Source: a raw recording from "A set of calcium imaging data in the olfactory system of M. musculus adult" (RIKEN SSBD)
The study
Two-photon GCaMP calcium imaging in living adult mice, of olfactory sensory neurons and of mitral/tufted cell dendrites in olfactory bulb glomeruli, during controlled nasal airflow and odor presentation. The collection varies airflow rate, odor, odor dilution, and periodic versus continuous airflow; each movie is one trial.

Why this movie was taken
It is one valeraldehyde 1:100 trial under continuous airflow, in a series that also has benzaldehyde trials. Cell type (mitral/tufted dendrites), odor, dilution and airflow mode are inferred from file labels; the odor itself may be pulsed. The GCaMP variant is not recorded. Both panels show the same 509 x 24 µm strip, 0.66 µm per pixel, enlarged 3x. Top: fluorescence, fixed contrast. Bottom: dF/F against the 47-52 s mean, 4 µm blur: black no change, red +30%, yellow +80%, white +150% or more (clipped), blue -25%, cyan -50%. There are 207 frames, 0.106 s apart, each the mean of 3 scans, covering 47.0-68.8 s of a 76 s recording. Stimulus times are not recorded; onset near 54 s is inferred from signal timing in sampled trials. No motion or bleaching correction; detector offset not subtracted.

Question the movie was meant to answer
Does calcium signal in this strip change around odor presentation under continuous airflow, and if so where, when and in which direction?

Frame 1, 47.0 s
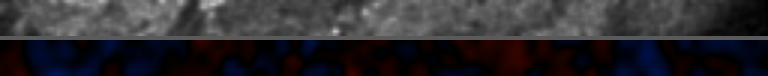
The strip probably crosses several olfactory bulb glomeruli, where mitral and tufted cells spread their apical dendritic tufts to receive glutamate from olfactory sensory neuron axons. In the mouse, each glomerulus collects axons from neurons expressing one odorant receptor, so an odor such as valeraldehyde, an aliphatic aldehyde, drives some glomeruli strongly and others little or not at all. Depolarized dendrites admit calcium through voltage-gated channels and NMDA receptors, and GCaMP brightens. Periglomerular and short-axon cells can inhibit the tufts and push calcium below its resting level. Sensory neurons also respond to airflow pressure itself, so continuous flow should remove much of the rhythmic, breathing-locked drive and leave mainly the odor to shape the response.

At this moment, before the inferred odor onset, the dendrites appear to be at rest. GCaMP fills a fine-grained neuropil along most of the strip, broken by a dark oblique gap, perhaps a vessel or a border between glomeruli, and fading at one end where labelled dendrites are sparse or out of focus. The dF/F shows only weak, scattered rises and dips around the pre-odor mean. These could be spontaneous activity or photon noise; no glomerulus-sized territory stands out as active.

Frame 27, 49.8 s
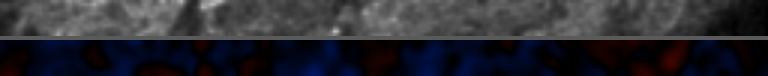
The mitral and tufted dendrites stay at rest, with no large or lasting calcium event, but their weak fluctuations already follow glomerular territories. The whole long stretch rises about 5% at 48.6 s and dips about 5% at 49.5 s, while the neighbouring neuropil near the dim end is then about 3-4% above baseline. Each change lasts only one to three frames. Noise from separate photons would not move a territory of about 150 µm together, so these are probably small shared signals in tufts with a common sensory input, with photon noise adding the finer speckle. A tuft strongly driven by its sensory axons should instead brighten far more and stay bright for several frames, because GCaMP decays slowly.

The dark gap and the small bright spots, perhaps somata or dendrites cut in cross-section, hold their positions, so sideways tissue movement is small. Continuous airflow alone evokes no obvious sustained response here, but this window is part of the dF/F baseline, so a steady flow-driven tone would be invisible.

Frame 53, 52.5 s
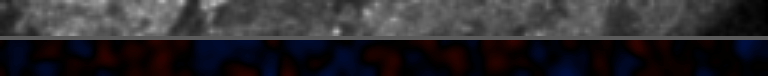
The dendrites remain without a sustained response, while their weak fluctuations continue to be organized by glomerulus. Near 50.7 s, the long stretch rises about 4% while the neighbouring territory, about 50 µm wide, dips by the same amount. The signs reverse about a second later and partly swap again by 52.1 s, meeting at the same sharp border, where resting fluorescence also steps. By 52.5 s only scattered patches remain.

The two halves of the long stretch rise and fall together, yet the two territories are almost unrelated over the quiet period, so these moments of opposite sign look like independent drifts rather than mutual inhibition. Mitral and tufted cells of one glomerulus share sensory input and are coupled by gap junctions and glutamate spillover, so their calcium can drift together, probably from spontaneous or residual airflow-linked drive. Independent territories argue against laser drift, although a small focus shift could mimic some changes. The brief rise beside the dark gap at 50.2 s is gone by 50.7 s and could be edge motion. Nothing yet resembles an odor response.

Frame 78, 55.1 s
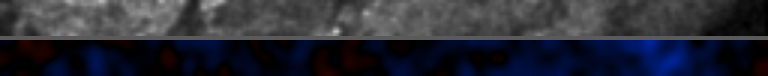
The mitral and tufted dendrites show no clear odor response, even though this interval passes the inferred onset near 54 s. The largest swings are in the glomerular neuropil near the dim end. It dips about 10% at 53.3 s, together with a weaker dip in the long stretch, nearly recovers, rises 8-9% near 54.6 s, then drops about 9% below baseline by 55.1 s. The long stretch makes its own brief rise of about 6% at 54.8 s. The first dip precedes the inferred onset, and the sign keeps reversing, so odor-evoked inhibition by periglomerular cells is not yet supported.

Shared fluctuations in synaptic drive within each glomerulus are the likelier source. A ring-like outline in the dim-end neuropil, clear at 54.7 s, fades in both deep dips, which fits dimmer dendrites but could also come from a slight change of focus. No sideways movement accompanies the swings, and texture elsewhere in the strip stays the same. The brighter glomerular neuropil at the other end stays near baseline, so any odor drive there is absent, delayed or too weak to see.

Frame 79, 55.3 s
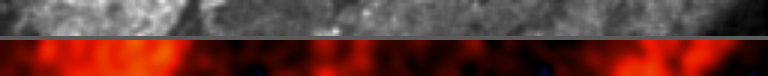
The mitral and tufted dendrites of at least two glomerular territories now take up calcium together, in what is probably the start of the odor response. Within a single frame, about 0.1 s, the bright neuropil beside the dark gap goes from baseline to roughly 35-40% above it over about 100 µm, and the rise stops sharply at the gap. The neuropil near the dim end swings from about 9% below baseline to about 25% above. A small structure at the border between the weakly labelled neuropil and the long stretch brightens as well, by about a third, while the long stretch itself gains only about 5%.

A rise this fast and this widespread within a territory suggests a synchronous volley of glutamate from sensory axons, perhaps amplified by shared excitation within each glomerulus. The unequal gains fit receptor-specific input. The fine texture brightens in place in both territories, so calcium entry rather than movement is the likely cause. The drive I called absent, delayed or too weak in the bright territory now looks delayed. Persistence over the next frames will test this.

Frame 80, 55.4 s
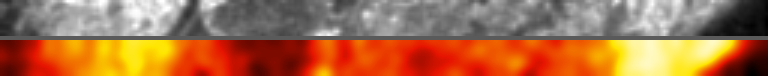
The odor-evoked excitation is probably now spreading across most of the strip's mitral and tufted dendrites, with each territory gaining calcium by a different amount. In about 0.1 s, the neuropil near the dim end climbs from roughly 25% to 115% above baseline, overtaking the bright territory beside the gap, now at about 60-80%. The long stretch between, nearly silent one frame ago, rises to about 40%, while a roughly 50 µm portion closer to the gap stays near 15-20%.

Receptor-specific input could explain this ranking: better-matched sensory axons release more glutamate, and this direct input supplies most of the excitation of mitral and tufted dendrites in other mouse experiments (PMC8578712). The stretch's later rise may reflect weaker or slower drive that takes longer to recruit its dendrites; a little out-of-focus light from active neighbours could add to it. Dendritic texture at the dim end brightens in place, favouring calcium entry. The response is thus broader than the two territories I first identified.

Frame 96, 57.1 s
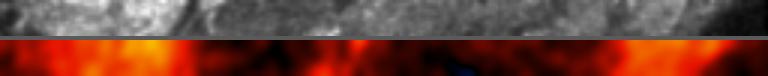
The mitral and tufted dendrites of the bright territory beside the gap sustain their calcium response and then begin to recover, while those of the dim end and the long stretch fire in rhythmic bursts. The bright territory holds a plateau near 70% above baseline, and 90-100% beside the gap, from 55.5 to 55.9 s, then eases to about 40-45% by 57.1 s with stable texture. This persistence supports an odor response; the decline probably combines waning sensory drive, inhibition and GCaMP's own decay.

The dim end peaks near 55.5, 56.1 and 56.7 s, each time at about 140-150%, and falls to 33-52% between. The long stretch follows the same rhythm but adapts quickly: it reaches about 105% at 55.6 s, then only 66% and 45%, with troughs sinking from 33% to 7%. The dim end's texture is the same in bursts and troughs and nothing shifts sideways, so rhythmic synaptic drive is more likely than movement of the tissue. The period, near 0.6 s, could come from pulsed odor or airflow, or from breathing. A second valeraldehyde trial shows the same pattern. The roughly 50 µm portion nearer the gap stays weakly responsive.

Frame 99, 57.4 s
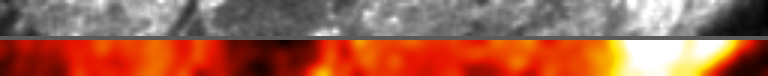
The mitral and tufted dendrites at the dim end and along the long stretch receive another burst of excitation, the fourth since onset, while those of the bright territory keep recovering. The dim-end neuropil climbs from about 40% to 70% above baseline at 57.2 s and to about 140-150% by 57.3-57.4 s. The long stretch gains little until 57.4 s, when it jumps from about 17% to 38% and small bright puncta appear within it. The bright territory meanwhile eases toward 35%, and the weak portion near the gap stays close to baseline.

The dim end also led the stretch at the first rise, so this order probably reflects stronger or earlier glutamate drive there, with the stretch's dendrites recruited slightly later. A single focus shift should change both together, and the dark clefts at the dim end hold their places, so rhythmic synaptic drive gains support. The stretch's peak is lower than in the three earlier bursts, while the dim end's is not, so the two territories adapt differently to the same odor.

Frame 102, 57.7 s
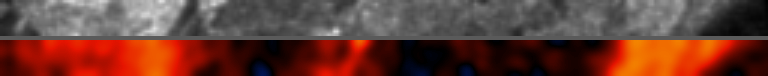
The mitral and tufted dendrites of the long stretch lose their latest calcium rise within about 0.3 s, while those of the bright territory hold theirs. The stretch falls from about 38% to 24%, then to near baseline, and its bright puncta fade with it. The dim-end neuropil drops over the same frames from about 150% to roughly 50%, still clearly elevated. The bright territory stays near 30%, strongest beside the gap.

This probably reflects a brief burst ending in the first two, against longer-lasting sensory drive or slower calcium clearance in the bright territory. Feedback inhibition from periglomerular cells could shorten the burst, but this recording cannot show that. The falls are smooth, with half-times of roughly 0.2 s, which a fast GCaMP variant could follow, so movement is not needed to explain them. The rise was staggered but the fall is shared, as expected if both territories lose their drive together after being recruited at different times. The few slight dips below baseline are too small and patchy to indicate inhibition.

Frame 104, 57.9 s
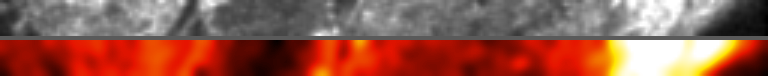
The mitral and tufted dendrites at the dim end receive a new burst of excitation, the fifth since onset, and those of the long stretch follow slightly less than 0.1 s later. The dim-end neuropil climbs from roughly 50% above baseline to over 100% at 57.8 s and about 150% by 57.9 s. The stretch barely gains at first, then rises to about 25% along most of its length. The weak portion nearer the gap stays close to baseline, and the bright territory holds near 30% without joining the burst clearly.

The bursts have come about every 0.6 s since onset, so the drive is rhythmic, perhaps from pulsed odor or from breathing despite continuous airflow. Dim-end dendrites may receive stronger, earlier glutamate and reach threshold sooner. The repeated lag supports synaptic drive. A benzaldehyde trial of the same strip shows the reverse order, with the stretch leading the dim end by about 0.25 s, so the order depends on the odor and is hard to explain by one recurring focus shift.

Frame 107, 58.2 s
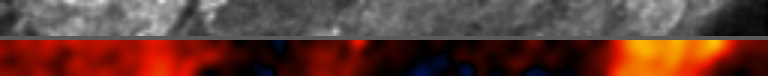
The latest burst of excitation ends in the mitral and tufted dendrites of the dim end and the long stretch, again with the dim end peaking slightly first. Its neuropil is already just past its peak at 58.0 s, while the stretch still climbs to about 33% above baseline. Both then fall together: the stretch reaches baseline by 58.2 s, with a few dips too slight to show inhibition, and the dim end drops to about 54%.

This fifth burst peaks about 0.6 s after the last, in step with those since onset, which strengthens the case for rhythmic drive. Between bursts the dim-end dendrites keep calcium that the stretch loses, which fits stronger odor input there. The dim-end texture, including its ring-like outline, keeps its form as it dims, so real calcium decline is likely. The bright territory only eases to about 20-25%, highest beside the gap, consistent with slow recovery from a separate, barely rhythmic response.

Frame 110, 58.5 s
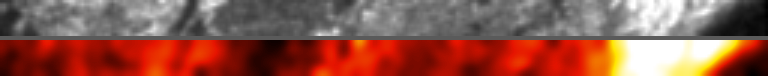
The mitral and tufted dendrites at the dim end enter a sixth burst of calcium entry, and those of the long stretch again follow slightly less than 0.1 s later. The dim-end neuropil holds near 50% above baseline at 58.3 s, jumps to about 120% by 58.4 s and reaches about 150% by 58.5 s. The stretch barely moves until 58.5 s, then rises to about 25%.

Bursts since 55.5 s keep a period near 0.6 s, so the drive is rhythmic despite continuous airflow; breathing or pulsed odor could set that pace. The constant order fits stronger, earlier glutamate release at the dim end. The ring-like outline is hard to see only because the whole territory is so bright; the texture itself stays in place.

A small structure where the stretch meets the weak portion brightens first, already rising at 58.3 s, and makes the bright spot beside it look wider. It has pulsed with each burst since onset and its peaks are shrinking, so it is probably an active dendrite or soma rather than shifted tissue. The bright territory stays near 20-25%, without a clear burst.

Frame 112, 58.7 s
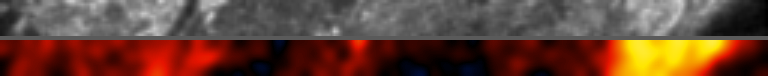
The sixth burst of excitation is probably ending in the mitral and tufted dendrites of the dim end and the long stretch, as glutamate drive wanes and calcium is cleared. The dim-end neuropil falls steadily from about 150% over baseline to roughly 120% and then 75%, still strongly elevated. The stretch slips from about 25% to 23%, then drops to about 6% in a single 0.1 s step.

That step is fast, but the stretch tends toward or below baseline between bursts, and a fast GCaMP variant could follow it, so it need not involve a change of focus. Both regions are already falling by 58.6 s, so the dim end's earlier peak in the last burst is not repeated here; the lag belongs to onsets rather than declines. The ring-like outline stands out again as the dim end fades, because peak brightness had merely masked it.

The bright territory eases to about 15-20%, consistent with slow, separate recovery. The few dips elsewhere are too slight to show inhibition.

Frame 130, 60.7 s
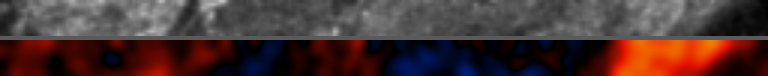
The dim-end mitral and tufted dendrites remain fully active through three more cycles, peaking near 59.1, 59.7 and 60.3 s. Peaks stay near 145-150% above baseline and troughs near 40-50%, about where they have been since 56 s, so this territory shows little adaptation to the odor. Its raised troughs probably combine sustained odor drive with calcium that is not fully cleared between bursts.

The long stretch behaves differently, swinging between about 21-28% and slightly below baseline, after a first peak near 105%. It has adapted strongly, probably because its sensory input or excitability has fallen, or because local inhibition has built up. Adaptation across repeated odor samplings that differs between glomeruli is known from other mouse experiments (PMC8578712). At each peak, the small structure at its border with the weak portion lights up beside a bright spot, more weakly each time. Tissue does not shift sideways and the dim end's texture is unchanged through the cycle, so both regions' bursts are credited to calcium. The stretch's slight dips are too small to show inhibition.

The bright territory recovers slowly to about 7-15%, with little rhythm.

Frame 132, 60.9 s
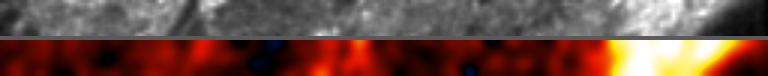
The dim-end mitral and tufted dendrites enter another cycle of calcium entry, about 0.6 s after the last peak and the tenth since onset, so the rhythm persists. Their neuropil climbs from about 40% above baseline to 70% and then 135% in 0.2 s. Judged from the fluorescence itself, this is within about a tenth of the earlier peaks, so the drive to this territory has hardly waned.

The small structure at the stretch's border with the weak portion brightens with the dim end, from about 10% to 35% and then 60% above baseline, which makes the neighbouring bright spot look wider. The ring-like outline is overtaken by the brightness around it while the texture stays in place, so calcium entry driven by sensory glutamate is the likely cause of both rises.

The long stretch moves only from slightly below baseline to about 9% above so far, again rising later than the dim end. The bright territory holds near 10%, without a clear burst.

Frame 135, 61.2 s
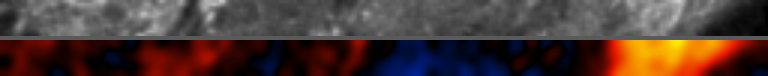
The tenth burst now ends in both regions: the dim-end mitral and tufted dendrites peak near 140% over baseline at 61.0 s, then fall to about 100% and 60% in two frames, probably as sensory glutamate drive wanes and calcium is cleared. The long stretch peaks at 61.0 s, near 23%, so its burst was late rather than absent.

The stretch then slips to about 11% and, in one further step, to slightly below baseline, most of all over the part next to the weak portion, which dips by about 5%. This is little deeper than the troughs between earlier bursts, so inhibition is not yet needed; periglomerular inhibition or a fall in ongoing drive could contribute. The fall is smooth and fits a signal decaying with a half-time near 0.13 s, plausible for a fast GCaMP variant, so a change of focus is not needed either.

The dim end stays well above its pre-odor level, consistent with persisting odor drive or calcium still being cleared. The bright territory eases only slightly, to about 5%.

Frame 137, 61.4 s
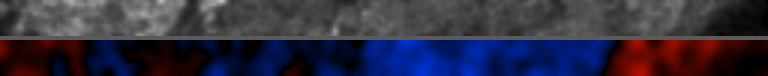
The mitral and tufted dendrites at the dim end lose most of the calcium signal they had kept between bursts, probably because odor drive is ending rather than pausing between bursts. Their neuropil falls from about 60% above baseline to 30% and then 13%, well below earlier troughs near 40-50%.

The long stretch sinks at the same time, to about 12% below baseline along roughly 160 µm, ending sharply at the dim-end territory, which is still above baseline. Such a coherent drop below rest could come from inhibition outlasting the odor or from loss of ongoing drive; suppression of mitral and tufted calcium below rest is known from other work (PMC8578712). The dim end's fall is a smooth decay with a half-time near 0.2 s, within reach of a fast GCaMP variant. The structure at the stretch's border dims with it, leaving the compact bright spot alone, as expected if its own activity had widened it.

The bright territory slips to baseline in patches while its texture holds, which fits near-complete recovery. The next cycle, due near 61.5 s, should show whether the drive has ended.

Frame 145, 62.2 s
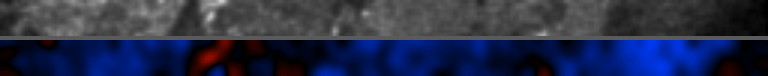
The mitral and tufted dendrites at the dim end lose their remaining calcium response and fall below their pre-odor level, probably because odor drive has ended. The burst due near 61.5 s does not come: their neuropil reaches baseline by then, then sinks smoothly to about 19% below it.

The long stretch reaches about 14% below baseline and then recovers by half, to about 7% below, while the bright territory drifts down to about 8% below. Inhibition outlasting the odor, loss of ongoing drive present during the baseline, or both could lower calcium this way. A second valeraldehyde trial shows the same undershoots, whereas after benzaldehyde the stretch is lowered about twice as much and the dim end stays raised, so a fixed bleaching or focus artefact is a poor explanation for the whole pattern.

The rhythm stops in all territories at once, after ten cycles, and was not seen before the response either, so it belongs to the odor period. Breathing alone would not be expected to disappear with the odor. Beside the gap, an elongated structure brightens and sharpens, suggesting a small focus shift that may add to the offsets.

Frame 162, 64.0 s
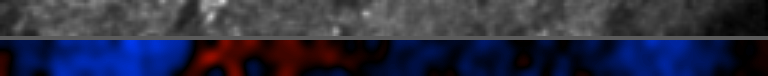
The mitral and tufted dendrites of the bright territory sink further below their pre-odor calcium level, probably through continuing inhibition or loss of drive that was present during the baseline. They slip from about 8% to 15% below baseline over nearly 2 s, most strongly beside the gap, with their texture largely in place. This is far slower than the earlier burst-linked drops. The dim-end neuropil, by contrast, recovers from about 19% to 12% below, and the long stretch eases patchily to about 4% below.

Across the gap, the weak portion rises to about 5-7% above baseline, locally 10%, and by 64.0 s this rise extends patchily to its border with the stretch. Opposite signs argue against bleaching or laser drift alone. They could reflect glomerulus-specific inhibition and disinhibition, but a slow focus shift, already suspected beside the gap, could also produce them.

No 0.6 s bursts return and the structure at the stretch's border stays dark, so the rhythmic odor drive remains absent.

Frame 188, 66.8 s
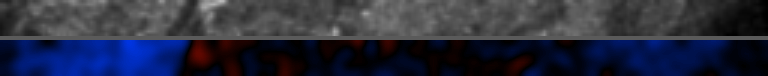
The mitral and tufted dendrites of the bright territory settle at a lowered calcium level, holding about 15% below baseline for nearly 3 s and ending sharply at the gap. Their earlier decline has levelled off, which argues against continuing bleaching or steady focus drift. Lasting periglomerular inhibition, or loss of flow-driven input present during the baseline, could explain it, as could a focus shift that has stabilized. In awake mice, airflow-evoked sensory firing does support a resting calcium level that differs between glomeruli (PMC13116878).

The weak portion stays only about 5% above baseline, briefly 10% near 65.6 s, when the long stretch deepens to about 9% below; otherwise the stretch lies about 3-8% below, and the two meet at the same border. By 66.8 s both are near baseline together. This simultaneous, opposite change resembles the pre-odor drifts of single territories and could be a small focus shift or shared shifts in glomerular drive; one frame cannot establish recovery.

The dim-end neuropil eases unevenly to about 7% below. No large bursts reappear, so the odor response still looks finished.

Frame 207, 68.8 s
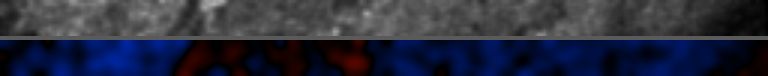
The mitral and tufted dendrites of the bright territory probably begin to regain calcium, as inhibition wanes or flow-driven input returns. Their signal lifts from about 15% below baseline to roughly 5% below at 68.2-68.3 s and is back near 10% below at the end, so the level I called settled is partly reversible and recovery is incomplete. A slowly relaxing focus shift could do the same.

The joint move toward baseline at 66.8 s was only a fluctuation: by 67.1 s the weak portion is again slightly raised, by about 3%, and the long stretch about 8% below, meeting at the same border. The stretch then wavers between baseline and 8% below, and the dim end stays about 7-12% below until it eases to about 5% in the last frames.

No burst returns. The trial thus shows territory-specific excitation from about 55.3 to 61.4 s, probably odor-evoked: ten rhythmic bursts, unadapting at the dim end and strongly adapting in the stretch, and a slow decay in the bright territory. Small lasting offsets of both signs follow, whose neural origin remains unproven in this trial alone.

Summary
Mitral and tufted dendrites receive glutamate from olfactory sensory axons within glomeruli, and their calcium, reported by GCaMP, reflects that drive as shaped by local excitation and inhibition. From 47 to about 55.1 s the dendrites showed only small fluctuations, mostly within 5% and up to 10% at the dim end, often shared across one territory. From 55.3 s, calcium rose across most of the strip, but unequally: about 70% in the bright territory beside the gap, about 150% at the dim end, 105% in the long stretch, and at most 27% in the weak portion. The bright territory held a plateau to 55.9 s and recovered slowly. The dim end and the stretch fired ten bursts, one every 0.6 s, until about 61 s. Dim-end bursts barely weakened, while the stretch's fell to about 21-23%. The rhythm then stopped. By 62.2 s the dim end lay about 19% below baseline; the stretch dipped about 14% and partly recovered, and the bright territory later settled about 15% below, while the weak portion was raised by about 5%. Lasting inhibition, loss of flow-driven input or a small focus shift could explain these offsets.

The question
Yes for excitation; only partly for suppression. Calcium changes clearly around the inferred odor period: the quiet strip at 47.0 s contrasts with broad excitation at 55.4 s, strongest at the dim end and in the bright territory. At 58.2 s the stretch is near baseline while both those territories remain raised; at 61.4 s the dim end is still above baseline while the stretch is about 12% below. By 68.8 s most of the strip is slightly below baseline, with the weak portion patchily above it. A second valeraldehyde trial repeats the bursts and the undershoots, and a benzaldehyde trial of the same strip gives a different pattern, so odor identity shapes the response. Without stimulus times or a no-odor trial, odor cannot be fully separated from airflow effects, and slight focus changes after the odor remain possible.

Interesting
1. A 0.6 s rhythm appears only during the response, despite continuous airflow, and makes ten cycles in each of the three trials examined. Pulsed odor, residual airflow cycles or breathing could set it. Texture stays in place and no rhythm of this size precedes or follows it, so I am confident it is mainly calcium, but not of its driver. Recording respiration and the odor valve would decide.

2. Neighbouring territories differ in adaptation and timing: the dim end keeps bursting at full size, the stretch fades to about a fifth of its first peak, and the bright territory decays slowly. The stretch rises about 0.07 s after the dim end in most bursts but falls with it; under benzaldehyde it instead leads by about 0.25 s. This could reflect different receptor input, or different mixes of mitral and tufted cells. I am confident of the contrast and moderately sure of the lag. Faster imaging over repeated trials, with sensory axons labelled in a second colour, would test it.

3. Offsets outlast the response, with the bright territory lowered and the weak portion slightly raised. They recur in the second valeraldehyde trial, while after benzaldehyde the weak portion and stretch are lowered and the bright territory is slightly raised. Glomerulus-specific inhibition or lost flow-driven input fits this odor dependence. My confidence is moderate, because a small focus shift could add to them. Volumetric imaging, blank trials and local GABA receptor block would distinguish these.

